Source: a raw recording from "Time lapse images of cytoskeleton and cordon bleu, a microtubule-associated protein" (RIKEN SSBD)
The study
The authors ask how microtubules affect condensate formation and actin assembly by the actin nucleator Cobl (cordon-bleu) at epithelial junctions. They combine live-cell imaging with cell-free assays using purified proteins.

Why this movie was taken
It is one of several cell-free TIRF recordings that compare actin alone with actin plus microtubules, with or without Cobl. This one is the control, with neither Cobl nor microtubules. Rabbit skeletal muscle actin (1 µM, 20% Alexa Fluor 488-labelled; concentrations from the general protocol) was mixed as monomers into polymerization buffer at room temperature with 0.5% methylcellulose. The glass carries inactivated (NEM) myosin to tether filaments. Grey is labelled actin, the only channel. TIRF detects mainly fluorescence close to the glass. There are 91 frames, 10 s apart (0 to 15 min); the delay between mixing and the first frame is unknown. Field 82 µm, 0.16 µm per pixel. Frames are lightly smoothed with one fixed contrast (gamma 0.85) and no bleach or drift correction; brightness cannot be compared with other movies.

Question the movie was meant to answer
What does actin by itself do near the glass over this period, as a baseline for the conditions with Cobl or microtubules?

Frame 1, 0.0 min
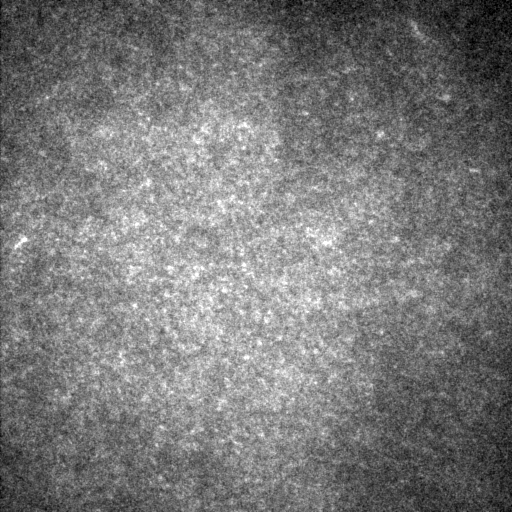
Purified muscle actin is at or near the start of spontaneous assembly here, with most of the visible label still not in resolvable filaments. ATP-actin monomers must first form unstable dimers and trimers, a slow step that nucleators such as Cobl bypass. Once a nucleus survives, it elongates mainly at its barbed end; from published rate constants, 1 µM actin should add roughly 1.5 µm per minute. This concentration is well above the critical concentration of about 0.1 µM, so net growth is expected until the monomer pool runs down. Inactivated myosin holds filaments without moving them, and methylcellulose crowds them toward the glass, where TIRF can detect them. With neither Cobl nor microtubules, the movie tests how many filaments actin makes by itself, and how they grow and arrange.

At present the actin gives a grainy haze, probably monomers and very short oligomers in solution or stuck to the glass; its brighter centre most likely reflects uneven illumination. A few short, elongated structures a few micrometres long, one near the left edge and a fainter one at upper right, may be early filaments or small aggregates. The close-up shows specks but no clear filaments. Because the mixing delay is unknown, some nucleation may already have occurred.

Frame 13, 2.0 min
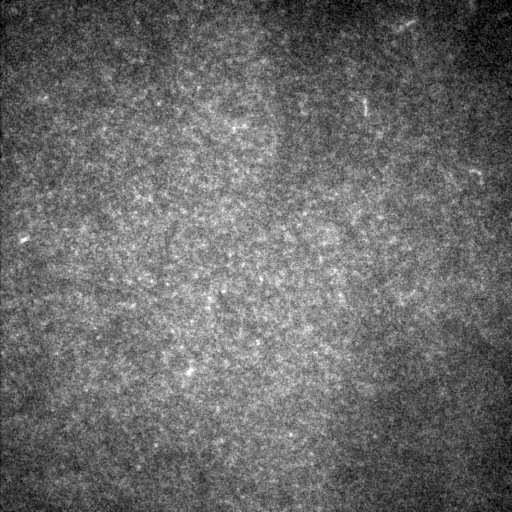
Actin is still assembling only sparsely: 2 min into the recording, a handful of short filaments lie near the glass, as expected if spontaneous nucleation limits the reaction. The upper-right structure now looks like a real filament rather than an aggregate. It stays about 3-4 µm long but swings through widely different angles, so it is probably held at one point by inactive myosin while Brownian motion rotates the rest.

A second filament, about 3 µm long, appears to its lower left by 1.3 min and stays there, tilting slightly. Arriving at that length, it more likely grew in solution and landed than nucleated on the glass. Other segments about 2-3 µm long show up near 0.8, 1.2 and 1.8 min and are gone 10 s later, so capture from solution is already happening but is weak. Near the right edge, a short segment lengthens from roughly 1.5 to 3 µm and bends, consistent with elongation, though more of it may simply have settled into the TIRF field. The left-edge structure does not lengthen and could be an aggregate. The central haze dims without filaments replacing it, so bleaching is a likelier cause than monomer depletion.

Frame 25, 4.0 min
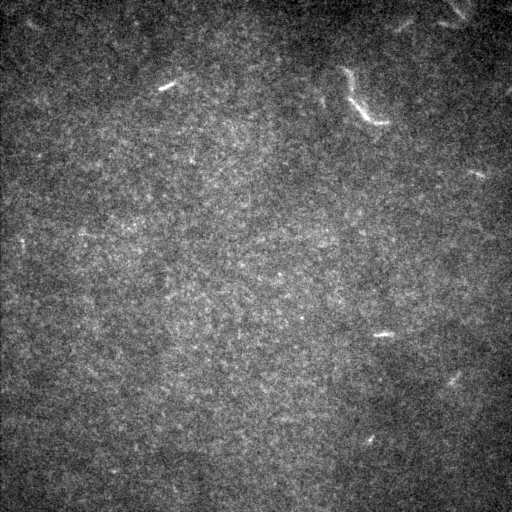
Actin has made longer filaments near the glass but is still assembling sparsely, as expected when spontaneous nucleation is slow. The clearest, next to the tethered second filament, is already about 7 µm long when it first shows at 2.2 min. It is out of view at 2.3 min and back at 2.5 min, if it is the same filament. It then bends and pivots, measuring about 7-8 µm at 3.0 min and 8-9 µm by 3.7. Arriving at nearly full length means that it grew mostly in solution. The later gain is about 1 µm and no larger than the changes caused by its ends dipping, so it gives no reliable elongation rate.

By 4.0 min this filament meets its neighbours in a kinked chain. Methylcellulose crowding may hold them together, but overlap, bundling and annealing cannot be told apart here. Other filaments arrive already 2-4 µm long, including one at upper left and one at lower right, while some remain visible only briefly, suggesting weak capture from solution.

The left-edge structure swings to a new angle, so it may be a short tethered filament rather than an aggregate. The right-edge and original upper-right filaments barely lengthen, perhaps because their growing ends lie outside the detection layer or are blocked.

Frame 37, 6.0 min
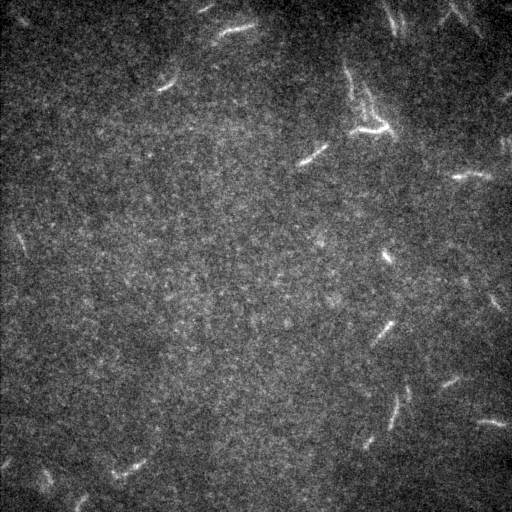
Actin is assembling faster near the glass: visible filaments roughly double, to more than 20, mostly after about 5 min. Continued spontaneous nucleation probably feeds this rise, but filaments that grew in solution also become easier for methylcellulose to press down as they lengthen. Many arrive already several micrometres long. Capture is still weak: two short filaments right of centre are present at 5.0 min and gone by 5.3.

Held filaments also elongate. One near the top gains about 1.3 µm in its first minute, near the rate expected at 1 µM, and the lower-right filament goes from about 3.5 to 5 µm while pivoting. The right-edge one lengthens more slowly, from about 3 to 4 µm, so its earlier stall was not a permanent block. Its apparent jump to more than 6 µm at 6.0 min takes only 10 s and adds a bright piece at one end, so a neighbour has laid itself alongside.

The kinked chain comes apart by 4.7 min, which argues for overlap rather than annealing. By 6.0 min, filaments there form a fan, probably crowded contacts; without branching factors, true branches are unlikely.

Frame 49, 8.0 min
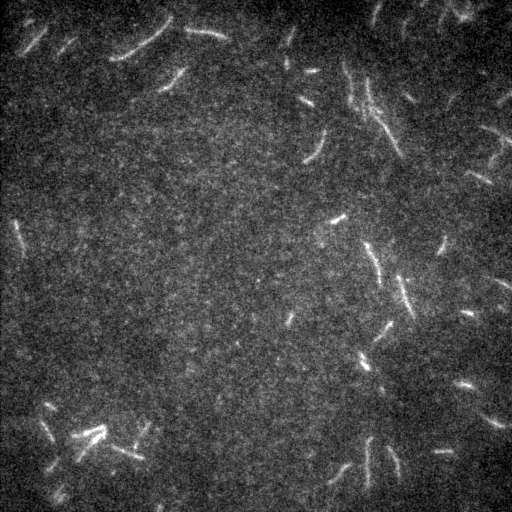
Actin keeps accumulating near the glass: visible filaments roughly double again, to more than 40. Capture from solution still dominates. Right of centre, two filaments about 6-7 µm long are present by 6.3 min where only a short segment lay at 6.0, too fast for elongation. One of that length had already touched down there at 5.8 min, so the short segment was probably part of a filament dipping out of the detection layer. The central-left area stays almost bare, and a filament seen there at 7.7 min is gone by 8.0. Inactive myosin may be patchy.

Steady elongation is becoming hard to find. The long upper-left filament measures about 9 µm until 7.2 min, about 13 µm ten seconds later, and then stays near that length. Polymerization at 1 µM would need about 3 min for such a gain, so an unseen stretch must have settled or another filament joined. Meanwhile, the two newcomers right of centre gain at most about 1 µm, and the 4-5 µm filament below them nothing. Blocked or photodamaged ends could explain this; general monomer depletion is not established.

The fan closes into a nearly aligned array about 14 µm long, probably overlapping filaments pressed together by methylcellulose, supporting crowded contacts rather than branches.

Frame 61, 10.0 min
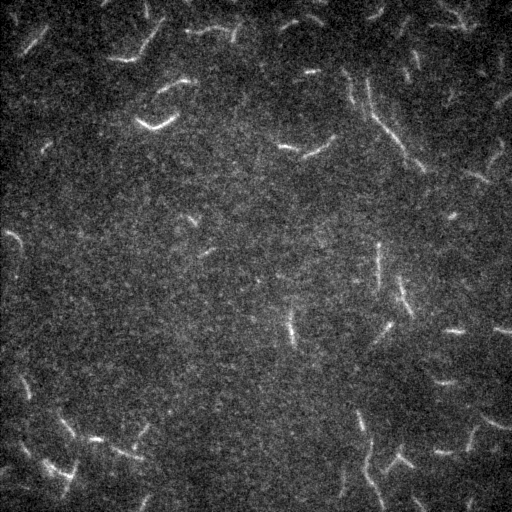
Actin is still gaining filaments near the glass, but more slowly: the visible number rises only modestly, to perhaps 50, because arrivals are partly offset by departures. A bright segment right of centre leaves by 8.7 min, and one in the sparse central-left area stays about a minute before vanishing.

Apparent length also depends on capture. One central filament shows about 2 µm, then 5, shrinks again and returns to 5-6 µm by 10.0 min. This fits its ends dipping in and out of the detection layer better than rapid assembly and disassembly.

True elongation has almost stopped in the held filaments, whose typical gain is now below 0.2 µm per minute. The two right of centre stay at 7-8 µm, as does the upper-left one at 12-13 µm. That one develops a sharp kink about 5 µm from its steadier end, probably where a tether bends it. A bottom filament stays at 9-10 µm until 9.3 min and then measures over 12 µm by 9.7 min, just where a short segment had lain beyond its tip. Such a step fits end-to-end contact or settling better than polymerization. Blocked ends, photodamage and a falling monomer pool remain possible reasons for the stall.

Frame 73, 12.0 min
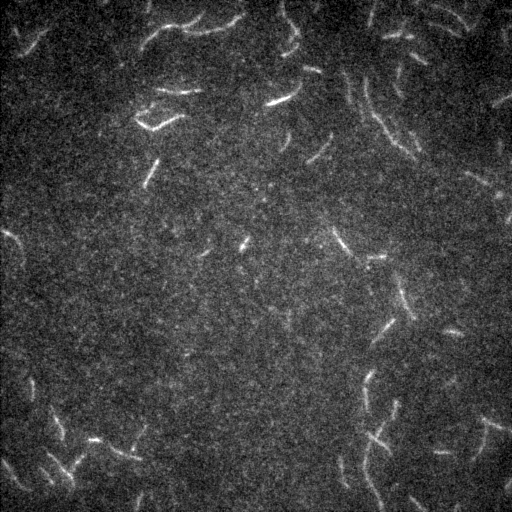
Actin near the glass is now closer to a balance between capture and release: roughly 50 filaments remain visible, but many have been exchanged. Several arrive already several micrometres long, including one about 5 µm long below the V-shaped filament by 10.2 min and one about 7 µm long upper-centre by 10.8. One of the two filaments right of centre, 8-9 µm long at 10.5 min, shows a gap at 10.8 and gives way by 11.2 min to pieces of about 5 and 3 µm that stay beside the same spot. The lengths add up, so severing is likely, though replacement by newcomers cannot be excluded.

The newcomers pivot or flex but barely lengthen, and the other right-of-centre filament stays at 7-8 µm. Held filaments as a group show no net elongation. Falling monomer, blocked ends and photodamage all remain possible. Newcomers often outshine long-held neighbours, probably because the latter have bleached.

A 3-4 µm segment that had been swinging against the end of a 7-8 µm filament near the top lines up with it at 10.2 min. The pair then stays aligned as one strand about 11-12 µm long, so crowded overlap, or possibly annealing, can last. The 12 µm filament's kink relaxes into a smooth curve by 11.5 min, and a Y-shaped group at lower right comes apart, again supporting contacts, not branches.

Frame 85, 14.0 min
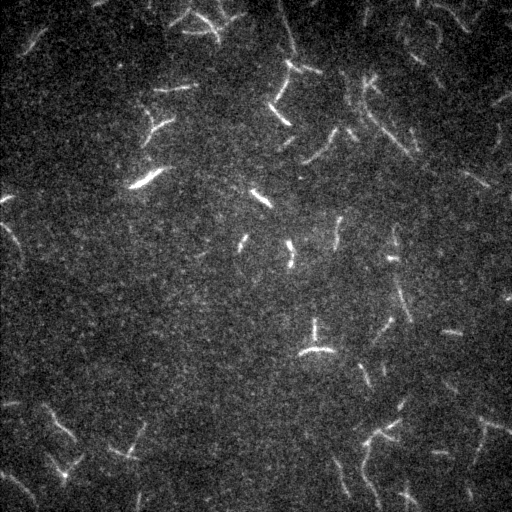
Actin keeps delivering filaments to the glass, and capture now reaches the previously sparse area near the centre, so patchy myosin can't be the whole explanation for that gap. A bright V-shaped pair lands below centre by 12.7 min and by 13.0 has opened into a T, which suggests that the two filaments arrived together rather than branched. Two bright newcomers, each about 4 µm long, join nearer the centre by 13.5 and 13.8 min. The T's thin neighbour is the central filament that kept changing length earlier. It goes in and out of view at the same spot and is unseen at 14.0 min, so its tether probably holds while the rest leaves the detection layer.

At left, a bright filament settles against a 5 µm one, separates, then meets it again. The thick rod at 14.0 min is probably the two pressed side by side by methylcellulose.

Length still changes in steps rather than steadily. A filament above centre goes from 6-7 to more than 8 µm within 10 s of 12.0 min and by 12.5 carries a brighter, less bleached end stretch. A lower-left one goes from about 7 to 9 µm between 13.3 and 13.5 min. Settling or joining explains such steps better than polymerization, while the short central filament stays near 3 µm despite pivoting freely. Monomer may therefore be running low, but blocked or photodamaged ends would look the same.

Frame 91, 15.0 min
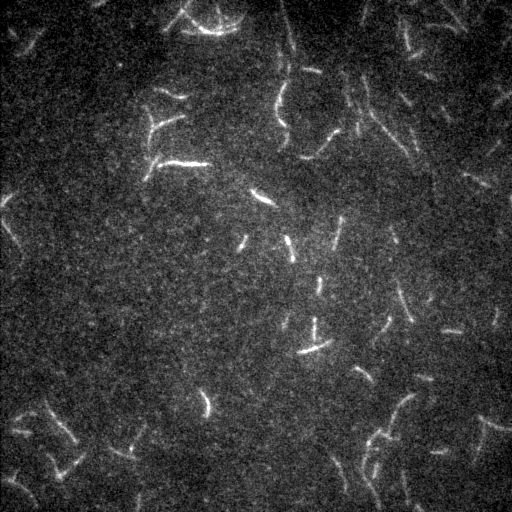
Actin is still trading filaments with the solution near the glass, with little net change. A bright filament about 5 µm long lands in the sparse area below centre by 14.2 min and stays, bending and turning without clearly lengthening. A 2-3 µm one lands above the T and pivots through a wide angle, as if held at one point. Another, near the left pair, appears only at 14.8 min, so capture remains weak.

The thick left rod opens by 14.3 min into a bright filament, about 8 µm long, and its thinner neighbour. They swing end to end, look continuous at 14.8 min, then cross again, confirming side-by-side contact rather than stable joining. The T's bar straightens and tilts while its stem barely turns, further evidence against a rigid branch.

The baseline in this recording is therefore sparse: over 15 min, actin alone yields roughly 50-60 visible filaments with mostly reversible contacts, though a V-shaped pair at lower left still pivots about its shared tip. Because many formed in solution, this count reflects capture as well as nucleation.

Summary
Purified actin must pass through unstable dimers and trimers before filaments can elongate, so without Cobl its assembly starts slowly. At 0 min most label was unresolved haze, and by 2 min only a handful of short filaments lay near the glass. Visible filaments rose to more than 20 at 6 min and more than 40 at 8 min, many arriving already several micrometres long. This suggests that they formed in solution and were pressed down by methylcellulose and held by inactive myosin. Held filaments elongated by about 0.6 µm per minute at 4-7 min, but hardly at all afterwards. Later gains came mostly as sudden steps, which fit settling or joining rather than polymerization. After about 10 min, arrivals and departures came closer to balance, leaving roughly 50-60 filaments at 15 min. Most contacts came apart, consistent with crowded overlap and no branching factor, but a few lasted for minutes. The haze dimmed, and long-held filaments dimmed at a similar pace, so bleaching is its likely main cause and it does not prove that monomer ran out.

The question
The movie partly answers the question. Actin alone assembles sparsely near the glass, giving mostly separate filaments a few micrometres long, with some reaching about 12 µm, and a few contacts. It forms no dense network or obvious condensate-like focus. The 0, 4 and 8 min frames show the slow start and rise; those at 12 and 15 min show the near-plateau. Nucleation itself cannot be measured, because the count mixes local nucleation with capture and release, and the mixing delay is unknown. The plateau is not a general property of the control: in the other two control replicates, filaments were still accumulating at 15 min, reaching roughly 100-150, and held ones still lengthened by about 0.3 µm per minute. This replicate alone would set the baseline too low, so any effect of Cobl or microtubules must be judged against all three.

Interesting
1. Stalled elongation. A 4-5 µm filament right of centre stays about the same length from 6 to 15 min, and a 7-8 µm neighbour from 7 min. Fresh arrivals barely lengthen either, so damage built up by long illumination at the glass is not the whole explanation. Low monomer or blocked ends are alternatives (stalling: fairly sure; cause: unsure). Vary light dose and add fresh, differently labelled monomer to mark growing ends.

2. Sparse centre. Few filaments settle near centre-left until late, where the early haze was brightest. Both other controls fill their centres by about 12 min, so this may be peculiar to this chamber. Strong illumination may impair growth or capture, or myosin may be unevenly spread (pattern: fairly sure; cause: speculative). Shift the stage mid-assembly to an unexposed area, and map labelled myosin.

3. Long-lived contacts. Unlike the contacts that come apart, two filaments at lower left, one ending against the other's side, keep nearly the same place from 7 to 15 min, and a V-shaped pair beside them pivots about a shared tip from 11 min. A shared myosin tether could pin both filaments, though chance overlap of separately held filaments is possible (persistence: fairly sure; linkage: low). Use two-colour filaments, vary myosin density and apply gentle flow.

